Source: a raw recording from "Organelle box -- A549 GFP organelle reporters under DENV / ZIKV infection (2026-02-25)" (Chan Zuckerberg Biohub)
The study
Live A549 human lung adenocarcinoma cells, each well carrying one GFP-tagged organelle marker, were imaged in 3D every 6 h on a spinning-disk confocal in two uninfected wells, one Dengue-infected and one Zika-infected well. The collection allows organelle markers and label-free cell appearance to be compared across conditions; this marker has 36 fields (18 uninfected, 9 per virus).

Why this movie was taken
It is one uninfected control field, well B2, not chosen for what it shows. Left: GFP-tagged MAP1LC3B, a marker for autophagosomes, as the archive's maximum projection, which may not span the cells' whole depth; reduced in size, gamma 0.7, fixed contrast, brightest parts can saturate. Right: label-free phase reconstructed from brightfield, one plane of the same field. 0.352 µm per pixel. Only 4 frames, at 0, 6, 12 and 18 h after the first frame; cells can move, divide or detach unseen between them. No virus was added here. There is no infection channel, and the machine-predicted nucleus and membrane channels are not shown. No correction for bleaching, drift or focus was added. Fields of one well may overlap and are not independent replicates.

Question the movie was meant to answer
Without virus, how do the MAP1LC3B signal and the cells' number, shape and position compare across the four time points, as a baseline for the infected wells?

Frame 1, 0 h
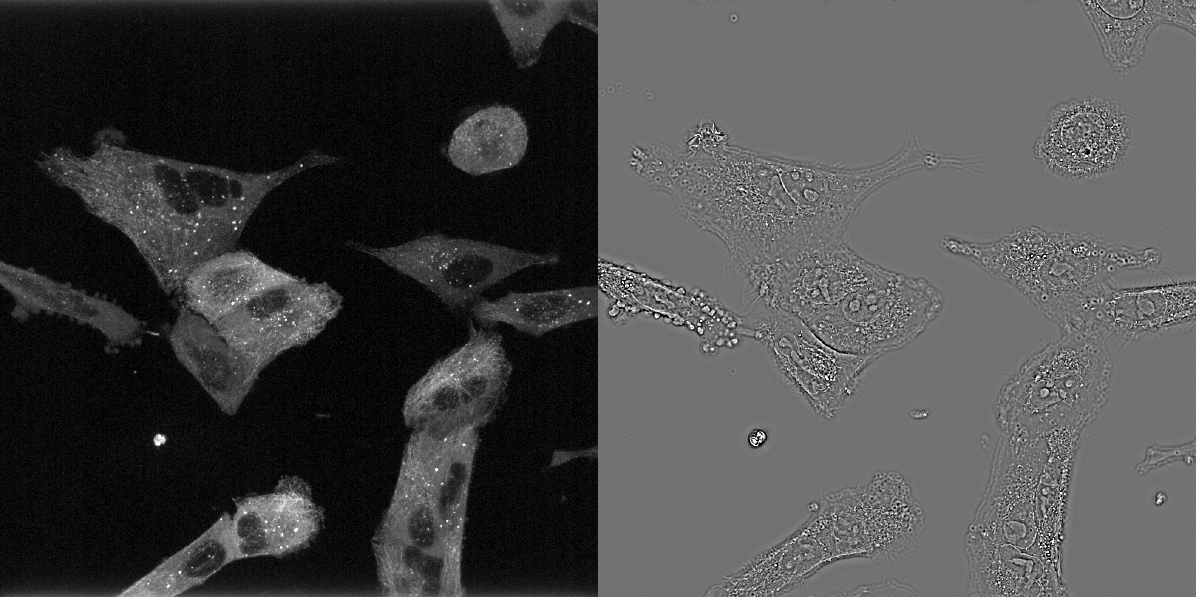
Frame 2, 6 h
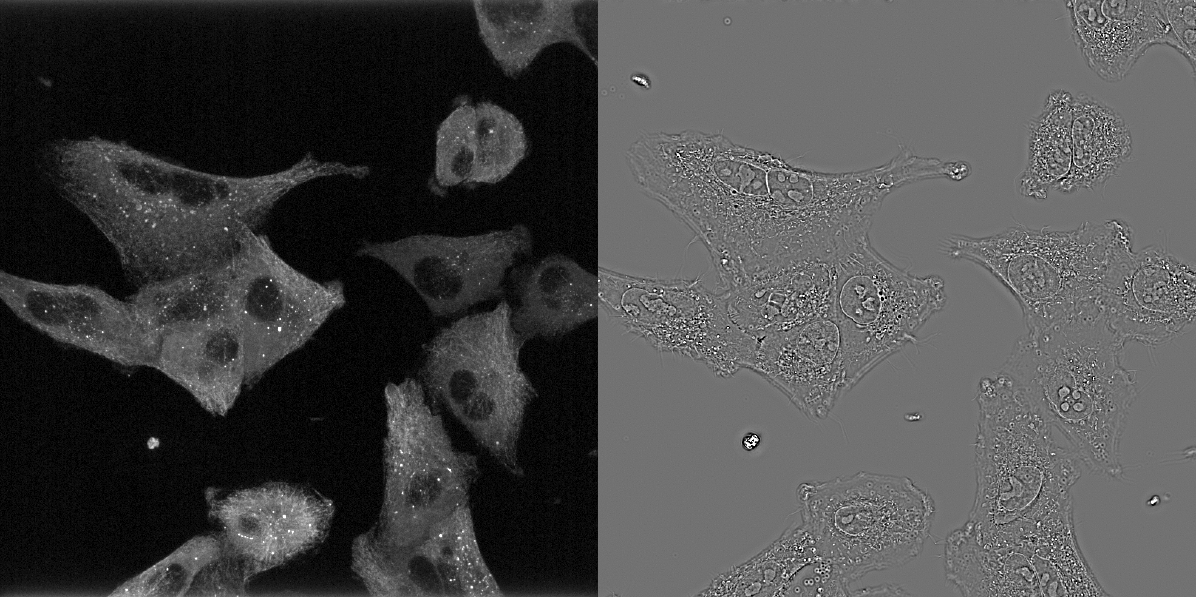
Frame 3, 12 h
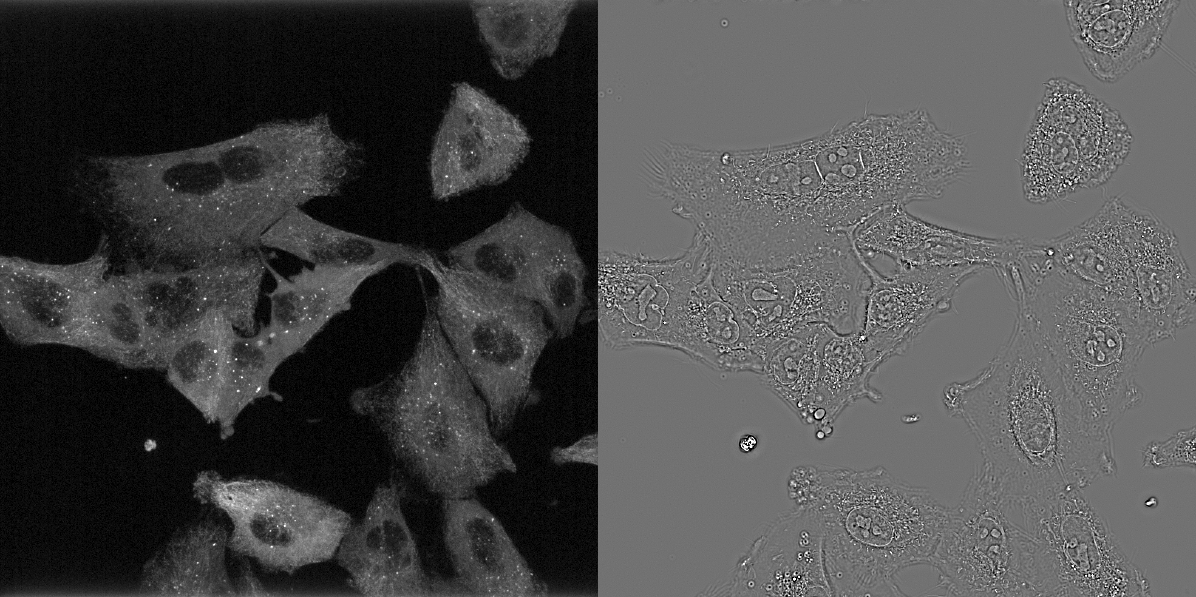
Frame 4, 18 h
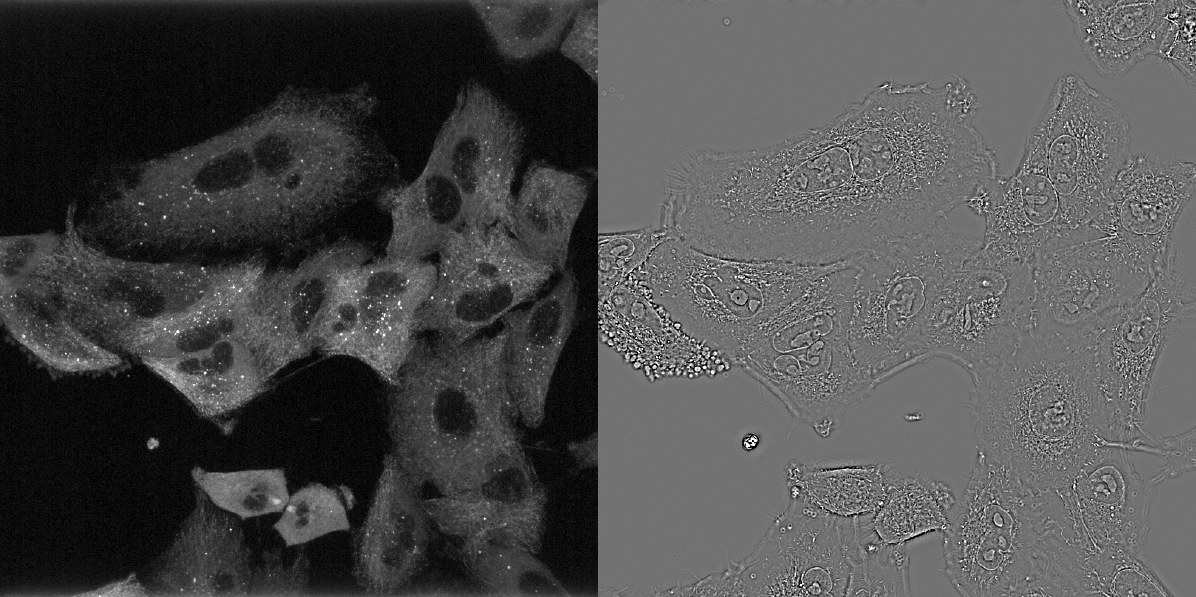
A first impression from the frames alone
Paired compact LC3B-rich bodies, one in each presumed daughter. Each presumed daughter holds one large, compact LC3B-rich body between its nucleus and the contact, far larger than ordinary puncta and roughly mirrored across the contact, where the signal dips. One body per cell in matching positions is unlikely to be chance. From other work, vesicles and recycling membranes gather near the bridge in late cytokinesis, and autophagy proteins associate with midbody remnants. The bodies could be clustered autophagosomes or lysosomes, pericentrosomal LC3B, or a tag aggregate that was split or gathered at mitosis. The frames do not separate these.

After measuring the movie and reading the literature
Paired LC3B glow flanks the daughter-cell bridge
In some pairs of cells that have just divided (3 of 8 checked), a protein normally used to mark recycling vesicles forms one soft bright patch in each daughter, facing the last contact between them; it may be sticking to leftovers of the division machinery, but that was not tested.

The cause cannot be settled here: there is no tubulin or centrosome marker, no depth and no frames between 6 h steps, and one test of the favoured cause, alignment with the bridge axis, failed.

The observation itself holds. At 18 h in this uninfected field, two small cells meet at a narrow contact, and each has one soft GFP-LC3B patch between nucleus and contact. The patches are 2-3 µm across, about twice as bright as nearby cytoplasm, unsaturated, and separated by a dark gap with a dense phase spot. Six hours earlier one larger cell lay there without a patch.

It repeats, but not always. I picked eight late-division pairs by eye from six movies. Both daughters have a clear patch in 3 of 8 pairs, one daughter in 3, neither in 2. Both-sided cases come from only two movies. The cut was set after seeing the data, and an automatic search was only partly specific. In one clear pair the patches were gone 6 h later. A matched pair is thus a recurring feature of some late divisions, not a rule, and a single split aggregate is unlikely.

What could it be? In this dataset the reporter also lights up filaments in interphase cells, and signal is raised at spindle or midzone positions in 4 of 5 dividing cells; the fifth is negative. A simple continuation is that LC3B then marks leftover central-spindle microtubules, which in HeLa cells fan out just outside the bridge; LC3 is called a microtubule-binding protein. I give this 45%, lowered from my first draft, because signal between the patches is below cytoplasm in 7 of 7 measured pairs and below half of it in 6 of 7, where bundled microtubules should be densest, though a bridge can curve out of the measured line.

The main rival, 35%, is LC3B around a centrosome or membranes gathered there. Centrosomes can move to the bridge side and LC3 can act with pericentrin; round shape and one-sided pairs fit this well. A tight cluster of autophagosomes (10%) fits less: autophagosome formation is repressed in mitosis, and LC3 is advised against as its readout then.

Maximum projection could merge bodies at different depths or brighten thick cytoplasm. It is unlikely to make the compact twofold patches in the three clear pairs, but it could explain the faint ones. Gamma was inverted before measuring.

The record has no paper. The nearest paper opened is PMC13121839, which shows the microtubules, not LC3. What remains new is a sighting in some live A549 pairs. These patches should not be scored as autophagy; tubulin and pericentrin with GFP-LC3B G120A would decide.

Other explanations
1. Pericentrosomal LC3B, or Golgi or recycling membranes near a centrosome on the bridge side (about 35%). For: round soft shape, dark bridge, one-sided pairs; centrosomes move toward the bridge in HeLa (PMC8933627); non-lipidated LC3 acts with pericentrin (PMC12834135). Against: midzone enrichment before the bridge stage. Untested: no centrosome or Golgi marker.
2. Cluster of autophagosomes or lysosomes (about 10%). For: LC3B is the classic marker. Against: smooth, not resolved into puncta; autophagy initiation is repressed in mitosis and restored after division (PMC7138195). An unresolved cluster is not excluded at 0.352 µm per pixel.
3. Tag aggregate split at mitosis (about 5%). Against: stage and place recur in 3 other movies; no precursor seen at 12 h.
4. Thick cytoplasm, chance or projection (about 5%). A maximum projection can turn a thick or folded region, or bodies at different depths, into one patch. Against: compact 2-3 µm patch at about twice cytoplasm in the clear pairs; recurrence. Not excluded for the faint pairs.

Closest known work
Nearest: PMC13121839 (opened): central-spindle microtubules in HeLa fan out just outside the bridge in early telophase. Same place and stage; tubulin stained, and a search of it for LC3 and autophagy gave no passage on LC3. What is left as new is only the sighting of a GFP-LC3B patch at that place in some live A549 pairs. PMC2843706 (opened): states that LC3 binds microtubules; passages found concern the nucleus. PMC12834135 (opened): LC3 and pericentrin in influenza entry, no division. PMC8933627 (opened): centrosomes and Rab11 endosomes move to the bridge; no LC3 in passages read. PMC7138195 (opened): autophagosome synthesis repressed in mitosis. PMC5087666 (opened): LC3 family proteins around internalised midbodies, one remnant after abscission. PMC4682058 (opened): TBK1 on spindle and midbody. PMC7525647 (opened): LC3 passages are Methods for blots. PMC6777357 (opened): an LC3-binding protein on microtubules; no division passage found.

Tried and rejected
Saturation: not the cause. Bridge-axis alignment as proof of microtubule bundles: failed. The ring-based ratio of a check gave up to 3.2x and was replaced, because the ring could include nucleus or background; the stricter reference gives 1.2-2.4x. My first draft said the spacing was 5.2-6.3 µm in all pairs; that is partly set by choosing the positions by hand, so it is not evidence. Automatic broad-blob search over 24 frames: 6 of the top 18 smooth blobs are these bodies, but the other 12 are not, and faint pairs rank as low as 1799, so it is not a blind confirmation. Puncta sizing is noisy near cell edges. Ten literature searches found no report of paired LC3 patches at telophase; coverage is open titles and abstracts only. Not runnable: z-stack, minute-scale imaging, tubulin, pericentrin, LAMP1, p62, G120A.

